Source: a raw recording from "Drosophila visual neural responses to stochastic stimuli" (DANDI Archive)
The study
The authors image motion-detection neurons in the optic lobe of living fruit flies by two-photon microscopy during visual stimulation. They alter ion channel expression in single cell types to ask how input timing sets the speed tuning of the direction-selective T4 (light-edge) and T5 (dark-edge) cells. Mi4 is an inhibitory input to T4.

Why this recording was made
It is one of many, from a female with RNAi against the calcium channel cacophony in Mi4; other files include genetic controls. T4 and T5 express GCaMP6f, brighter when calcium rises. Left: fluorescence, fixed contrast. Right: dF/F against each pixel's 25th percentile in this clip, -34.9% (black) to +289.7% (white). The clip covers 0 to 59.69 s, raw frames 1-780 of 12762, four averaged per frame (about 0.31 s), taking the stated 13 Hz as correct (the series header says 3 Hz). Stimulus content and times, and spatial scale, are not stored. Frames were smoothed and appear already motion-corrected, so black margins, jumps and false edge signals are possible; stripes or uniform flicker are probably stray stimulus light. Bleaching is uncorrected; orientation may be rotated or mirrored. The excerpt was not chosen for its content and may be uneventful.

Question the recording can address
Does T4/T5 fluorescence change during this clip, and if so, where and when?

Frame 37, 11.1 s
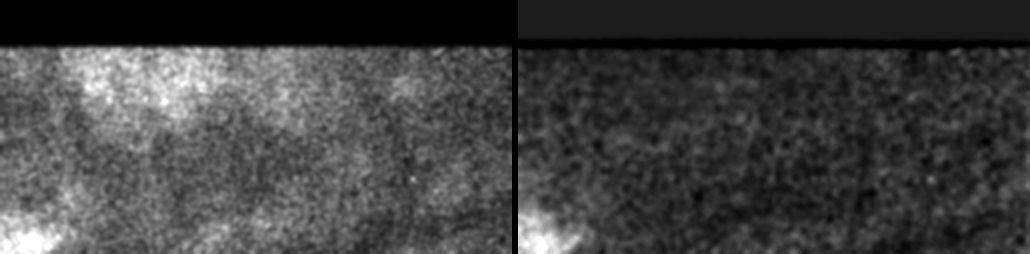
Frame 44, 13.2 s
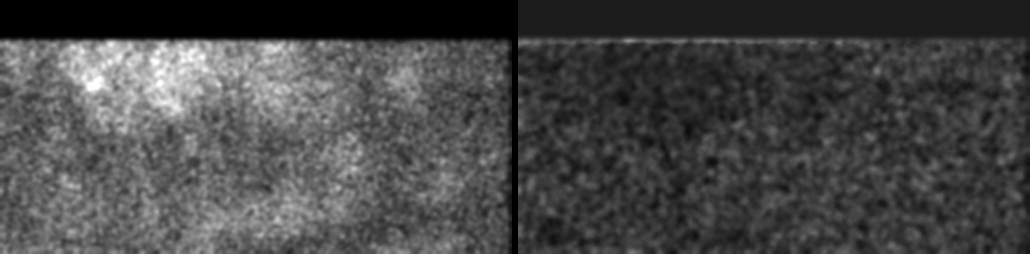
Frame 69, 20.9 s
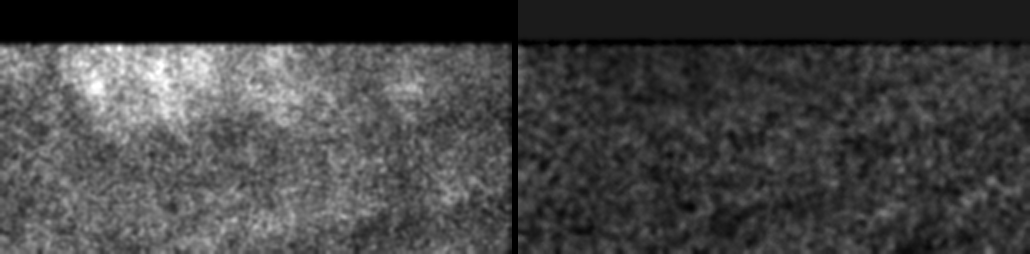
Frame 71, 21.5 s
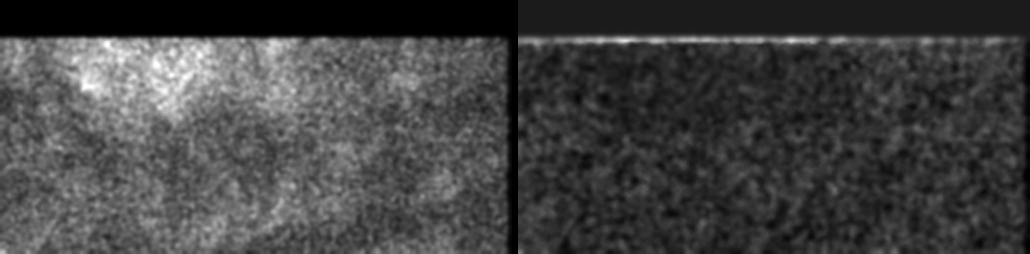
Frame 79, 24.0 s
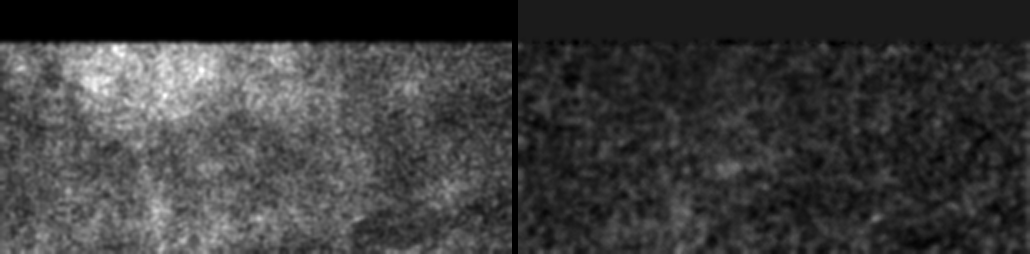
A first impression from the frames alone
Corner region responds strongly to rising light whichever way the wave travels. Seen: strong rises at 11.1 s (wave starting here) and 35.4-35.7 s (wave arriving from the far side), both while stray light climbs, and again at 59.7 s. With falling light the corner is weak at 23.4 s and more diffuse at 48.0 s. The 11.1 and 35.7 s sites are adjacent, not identical. Known: Mi4 inhibition on one flank of T4 helps suppress the non-preferred direction. Inference: this is probably T4-rich neuropil. The two-way response means either intermingled opposite-preference subtypes, or T4 terminals with weakened direction selectivity, which reduced Mi4 release could produce. The movie cannot choose between these, but the pattern bears directly on the study's manipulation.

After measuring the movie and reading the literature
A light-edge patch answers motion both ways
One corner of this fly's motion-vision tissue lights up for what appear to be bright edges moving in either of two opposite directions; two of three control flies also have spots that do this, so it is probably mixed cell types in one place, though the best-matched control showed none and the cause is untested.

Untested first: tissue layer, single-cell identity and stimulus are unknown, there is one full trial per direction, and layer-matched controls are not available. The cause of the two-way response cannot be settled here.

What is seen is solid. Narrow waves of calcium signal cross the tissue twice from left to right and then twice from right to left, as stray light rises, falls, rises and falls. The bottom-left corner peaks 421 units above the frame median in the first rising-light wave and 247 in the reversed one; a fifth event reaches 326 as the clip ends. Falling light gives about 115. With a transient-only measure, 42 of 43 responsive corner blocks exceed the quiet-time null in both directions. The sites overlap (Jaccard 0.66) but are shifted. Preference runs from left-to-right at the edge to the reverse about 20 or more native pixels in (r=-0.81; 23 versus 12 blocks). No block is fully one-way.

Processing could have shaped this, though not made it. Smoothing correlates pixels to about 3 px, less than the gradient's length. Optical blur can mix neighbouring processes and is part of the mixing explanation. Four-frame averaging blunts peaks, clipping lowers selectivity at the left edge, the frame cuts the patch, and the excerpt truncates the repeat.

The other five movies follow the same light cycle. Two-way bright-edge blocks number 180/238 and 105/226 in the other RNAi flies, 38/43 in the TNT control, 99/279 in the CT1 control and 0/19 in the Mi4-driver control. So two of three controls show it. A compact TNT patch has 29 of 31 blocks two-way, with selectivity 0.27 against the corner's 0.22. This shows the knock-down is not needed for such a patch. Two facts count against my reading: the best-matched control had none, although it moved and had few responsive blocks, and the TNT patch has no reversing gradient (31 of 31 prefer one direction), so plain incomplete selectivity fits it too. The finding that bright-edge blocks are less selective than dark-edge ones holds in all five movies with enough blocks, two of them controls, so it does not single out Mi4.

I put subtype mixing at about 65%, weakened Mi4 inhibition at 17% and ordinary incomplete selectivity at 15%. The source paper could not be read. The nearest opened work, PMC13211874, shows more null-direction T4 response when C2 or C3 is blocked; nothing here adds a new mechanism.

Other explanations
1) Reduced Mi4 release weakens T4 selectivity: about 17%. For: two-way ON blocks are 43/53, 180/238 and 105/226 in RNAi flies and 0/19 in the driver-matched Mi4 control; median ON |DSI| 0.29, 0.40, 0.56 versus 0.27 (TNT), 0.62 (CT1), 0.81 (Mi4). Against: TNT control 38/43, as high as any RNAi fly; CT1 control 99/279; n=3 against 3, layers unmatched. Rising-light blocks are less selective than falling-light blocks in all 5 movies with enough blocks, including both such controls (0.27 vs 0.51; 0.62 vs 0.67), so that asymmetry is not specific to knock-down. The controls lost frames in the bright-edge windows (TNT 6+1, CT1 3+3, Mi4 3+0).
2) Ordinary incomplete selectivity of T4 calcium, in any genotype: about 15%. Fits the TNT patch, where all 31 blocks share a preference. Less good for the reversing gradient in the corner. Not separable here.
3) Stray light, motion, or processing: <3% for the rise itself. It is local, far above null, and survives a transient-only measure.
4) Non-directional flash response: against, the wave reverses order.

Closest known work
Nearest opened: PMC13211874 (passages). T4/T5 calcium imaging with pixelwise DSI; blocking C3 tended to enhance T4 responses to all directions (significant for null), and blocking C2 raised responses to directions over 90 degrees from preferred. Same: T4 imaging, null-direction response when an inhibitory cell is blocked. Different: C2/C3, not Mi4; many flies; layers assigned.
PMC7069908 (passages opened): review. All four T4 subtypes are present per column, Mi4/C3/CT1 lie on the null side, and Mi4 block was reported to have no effect on directional behaviour (citing Strother 2017, not read). Same: supports both mixing and a possible Mi4 role. Different: no such patch.
PMC5047565 (passages opened): cardinal directions activate separate adjacent lobula-plate layers; this argues against much opposite-direction overlap within terminal layers, except at borders. Different: wild type, gratings.
PMC5582866, PMC4978522 and PMC8769539: search openings only.
Left as new: only this one corner in one fly; no new mechanism.

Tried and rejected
A first block analysis flagged movement by image correlation and discarded the response frames (main n=1): failed its positive control. A second kept CT1-control frames with missing image parts, giving a false rectangular two-way response. A brightness-based rejection crashed (main-movie output unaffected, no frames rejected). A check used a threshold from a shorter window than the response window and counted any lasting step, so it could inflate two-way counts: it gave 21% in the Mi4 control, where a check gives 0/19. My first draft's "5 of 5" and "ON no less selective than OFF in the other RNAi flies" rested on it and are withdrawn; a check replaces it.

